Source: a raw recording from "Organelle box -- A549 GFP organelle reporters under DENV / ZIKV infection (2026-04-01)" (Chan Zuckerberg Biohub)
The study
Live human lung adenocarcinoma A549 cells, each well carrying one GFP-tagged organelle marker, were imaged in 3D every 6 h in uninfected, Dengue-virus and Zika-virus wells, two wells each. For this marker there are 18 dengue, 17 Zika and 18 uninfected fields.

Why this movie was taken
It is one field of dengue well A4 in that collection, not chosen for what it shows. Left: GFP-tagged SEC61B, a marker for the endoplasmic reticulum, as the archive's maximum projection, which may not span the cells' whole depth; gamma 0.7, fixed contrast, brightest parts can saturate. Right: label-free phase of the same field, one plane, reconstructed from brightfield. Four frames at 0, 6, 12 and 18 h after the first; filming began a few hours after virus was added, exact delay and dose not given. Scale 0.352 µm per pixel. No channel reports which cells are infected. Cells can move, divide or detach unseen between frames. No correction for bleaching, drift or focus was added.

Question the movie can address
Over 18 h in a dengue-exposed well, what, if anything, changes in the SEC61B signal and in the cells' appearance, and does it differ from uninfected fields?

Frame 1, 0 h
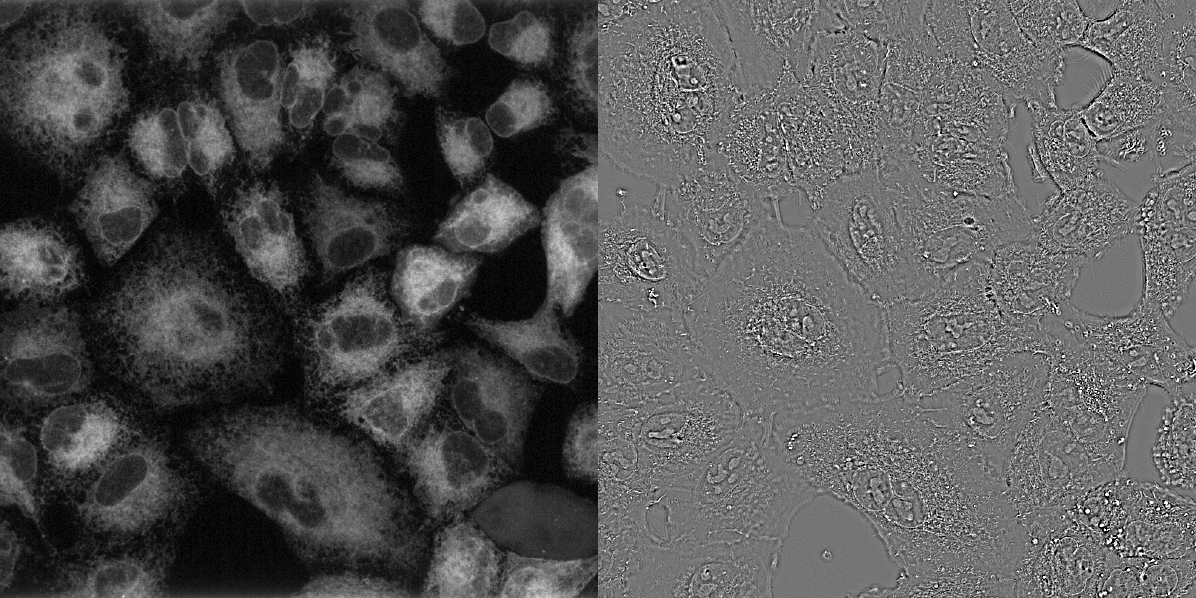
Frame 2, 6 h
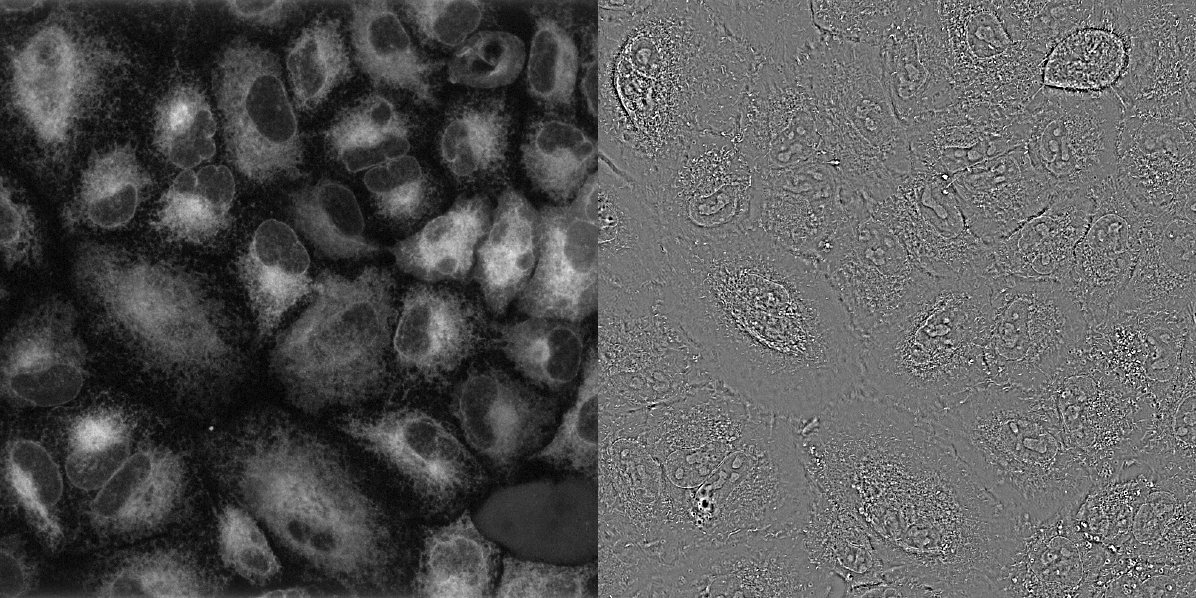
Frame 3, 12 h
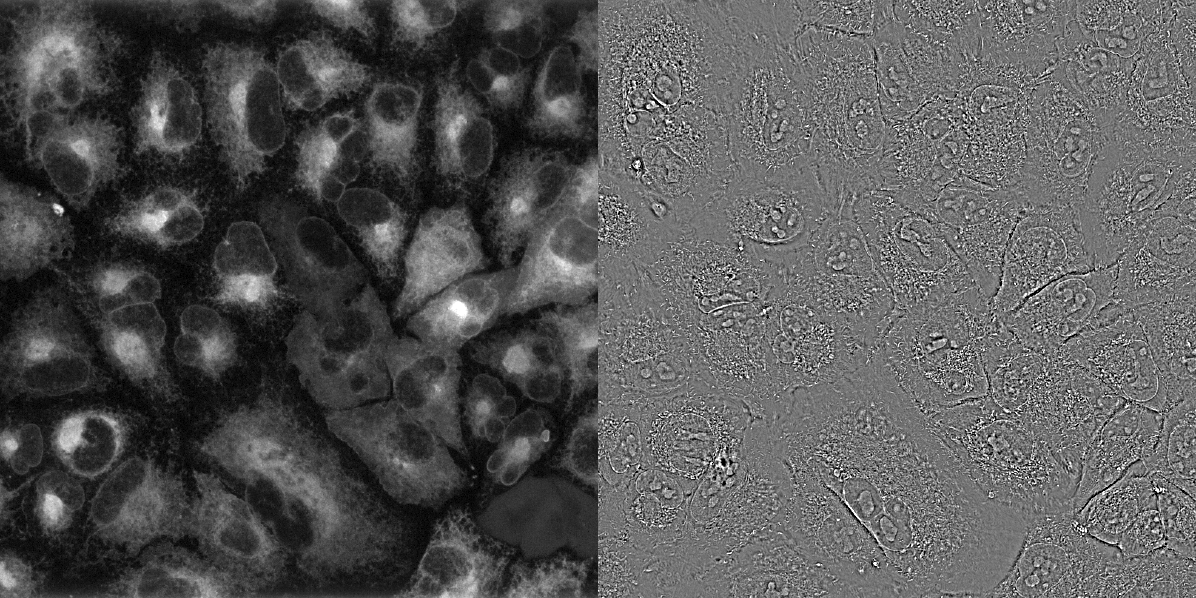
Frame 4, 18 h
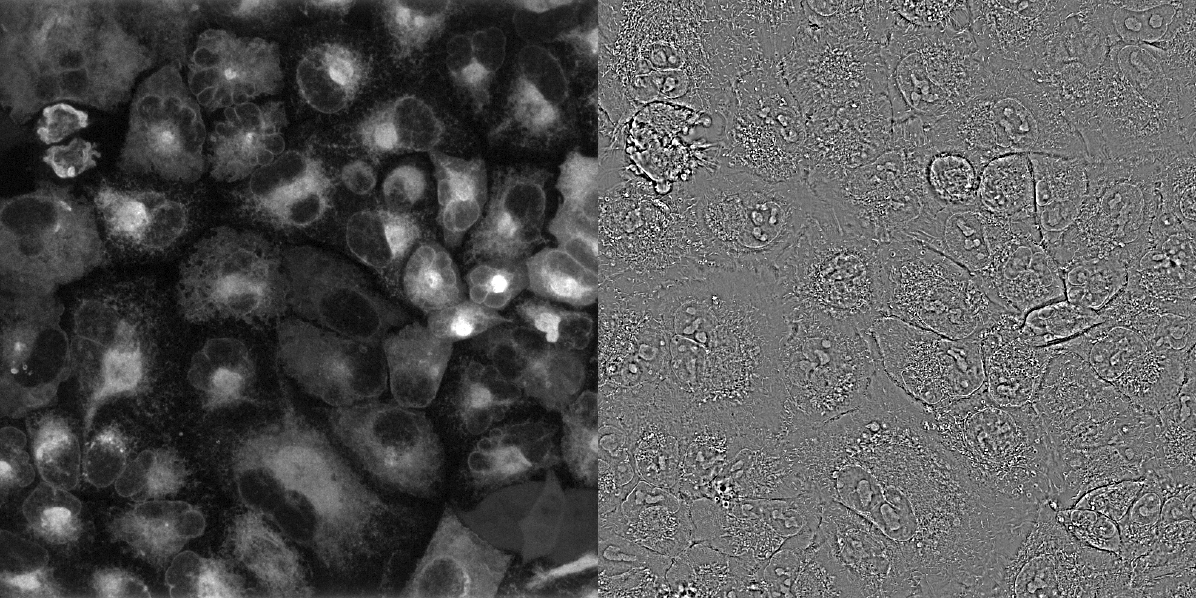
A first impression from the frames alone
Compact juxtanuclear SEC61B masses appear in a narrow window in many separate cells. Seen: broad graded caps at 6 h give way to sharply bounded bright masses in many cells at 12 h, and more at 18 h. The counts in the summary (1, 3, 17, 25) rise in the virus fields and not in the two uninfected fields. The largest step falls in one 6 h interval and in cells scattered through the field. Inference: this fits near-simultaneous first-round infection rather than cell-to-cell spread from a few foci. Other work describes compact juxtanuclear flavivirus compartments, but enrichment of a translocon subunit there need not mean replication membrane.

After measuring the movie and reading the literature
Bright ER clumps beside nuclei in dengue wells
In one field from each of two dengue wells, about half to two thirds of the scored bright spots of the endoplasmic reticulum marker had become compact masses, mostly beside the nucleus, by 12 to 18 hours of filming, against under a tenth in two uninfected fields, which fits a virus-driven gathering of this membrane that others have already described.

No channel shows virus, so whether the changed cells are infected, and what the masses contain, is untested. What follows is one field from each of six wells.

In uninfected A549 cells SEC61B marks a lacy endoplasmic reticulum with a broad, graded cap beside an often lobed nucleus. The dengue field starts alike. By 12 h many cells carry a compact bright mass beside or between the nuclear lobes, and by 18 h more do.

A local-contrast detector on linearised intensities found 5/37, 8/37, 23/40 and 30/46 positive candidates at 0, 6, 12 and 18 h in the main movie, and 2/34, 9/30, 20/42 and 29/46 in the second dengue well. Uninfected fields never exceeded 4 per frame. Of shuffled detections inspected before unblinding, 34/44 dengue and 0/10 uninfected were compact masses. Independent shuffled crops agreed for dengue, 22/32 against 1/32, though I had seen the movies beforehand.

Zika is weaker. Well A5 rises to 15/40; well A6, at 8/38, is not significantly above uninfected (p = 0.08), and Zika crops did not differ from uninfected (3/32, p = 0.61). About a quarter of inspected Zika detections were vesicle-like bodies or dying cells.

Crowding does not explain the 12 h rise: uninfected cells at equal spacing lack masses. It may add to the main movie at 18 h, where positives have closer neighbours (p = 0.031). Saturation is negligible. Maximum projection can exaggerate thick regions, and without the stacks I cannot measure that, but it applies equally to the flat uninfected fields.

'Narrow window' is too strong: some candidates pass by 6 h, and the second dengue well keeps rising to 18 h. Near-synchronous first-round infection fits the unclustered pattern at 12 h in both dengue fields, but main-movie clustering at 18 h (p = 0.001), coarse sampling and unknown dose leave it about even.

The best explanation is known flavivirus gathering of ER. Zika does this in living HeLa cells, with viral RNA and proteins in the mass, and the text extends it to dengue (PMC10754076). Sec61β-GFP forms a dense dsRNA-overlapping region in Zika-infected U87 cells (PMC7708840). Perinuclear ER signal rises in live dengue infection (PMC9640912), and A549 cells gather ER under Japanese encephalitis virus (PMC11915877). The record reports no result, and I found no paper for it.

The observation is real and associated with dengue exposure. Only the combination of marker, cell line and virus remains new. Viral staining and scoring of all 53 fields would settle the rest.

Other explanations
1. Crowding or cell-shape change: about 5%. For: at 18 h main-movie positives have closer neighbours than negatives (74 vs 89 px, p = 0.031), with the same direction, not significant, in both Zika fields (p = 0.099, 0.076). Against: no such difference at 12 h in either dengue field (p = 0.76, 0.75), and uninfected A1 has the same spacing at 18 h (81 px; main 82, DENV A3 81) with few positives, 4/38.
2. General ER stress, interferon response or dying, with ER bunching but no replication membrane: about 12%. For: dying and diffuse-GFP cells occur in virus fields. Against: many masses are in attached cells with reticular ER. Not separable without viral stain.
3. Reporter aggregation or a non-ER body: about 5% for the bulk, more for the smallest bright spots; 8 of 30 inspected Zika detections were vesicle-like or dying.
4. Projection, focus, display: about 3% for the whole effect. A maximum projection makes thick or rounded cells look brighter, so some masses may be overstated, and it may omit depth. But all wells share it and uninfected fields stay flat. No z-stack was available to test thickness.
5. Well-to-well difference: two wells per condition, one field each; both dengue wells agree.

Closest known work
Nearest: PMC10754076 (opened; text passages, figures not viewed). Live super-resolution imaging of an ER reporter (RR-mNeonGreen) in HeLa cells: Zika gathers ER into perinuclear 'main replication compartments' with dsRNA and NS proteins, rising from 16 hpi to over 80% of infected cells at 32 h; the text says dengue does likewise (Figure S2B-E caption range, not seen). Same: place, compact bright ER, rising fraction of cells. Differs: cell line, reporter, viral stain, Zika as main virus, and areas of 50-300 µm² against my half-maximum areas of about 18-24 µm² (different measures).
PMC7708840 (opened): Sec61β-GFP itself in fixed Zika-infected U87 cells at 48 h; dense crescent of central ER overlapping dsRNA. Same marker; differs in cell line, virus and single time.
PMC9640912 (opened): live dengue reporter; perinuclear ER signal rises with infection, not in uninfected cells. Differs in reporter and measure.
PMC11915877 (opened): Japanese encephalitis virus concentrates perinuclear ER; A549 among the cell types. Differs in virus.
PMC8435300, PMC13517270 (not opened, search text only): Zika factories of deranged ER; juxtanuclear ER-derived compartment.
Left as new: only the combination of dengue, SEC61B-GFP and living A549 cells with this time course.

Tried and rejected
Single-scale detector missed broad masses and marked dying cells; replaced by the two-scale version. I suspected that the 18 h clustering came from dying cells, but it stayed after removing them. Crowding was tested and cannot explain the 12 h rise, but may contribute to the 18 h main pattern. My first draft said the rise held in all virus wells; ZIKV A6 fails that by count. Same-cell conversion from broad cap to compact mass was looked for by eye (a check picture); identity over 6 h gaps is uncertain, so it is not claimed. A sixth movie was refused.

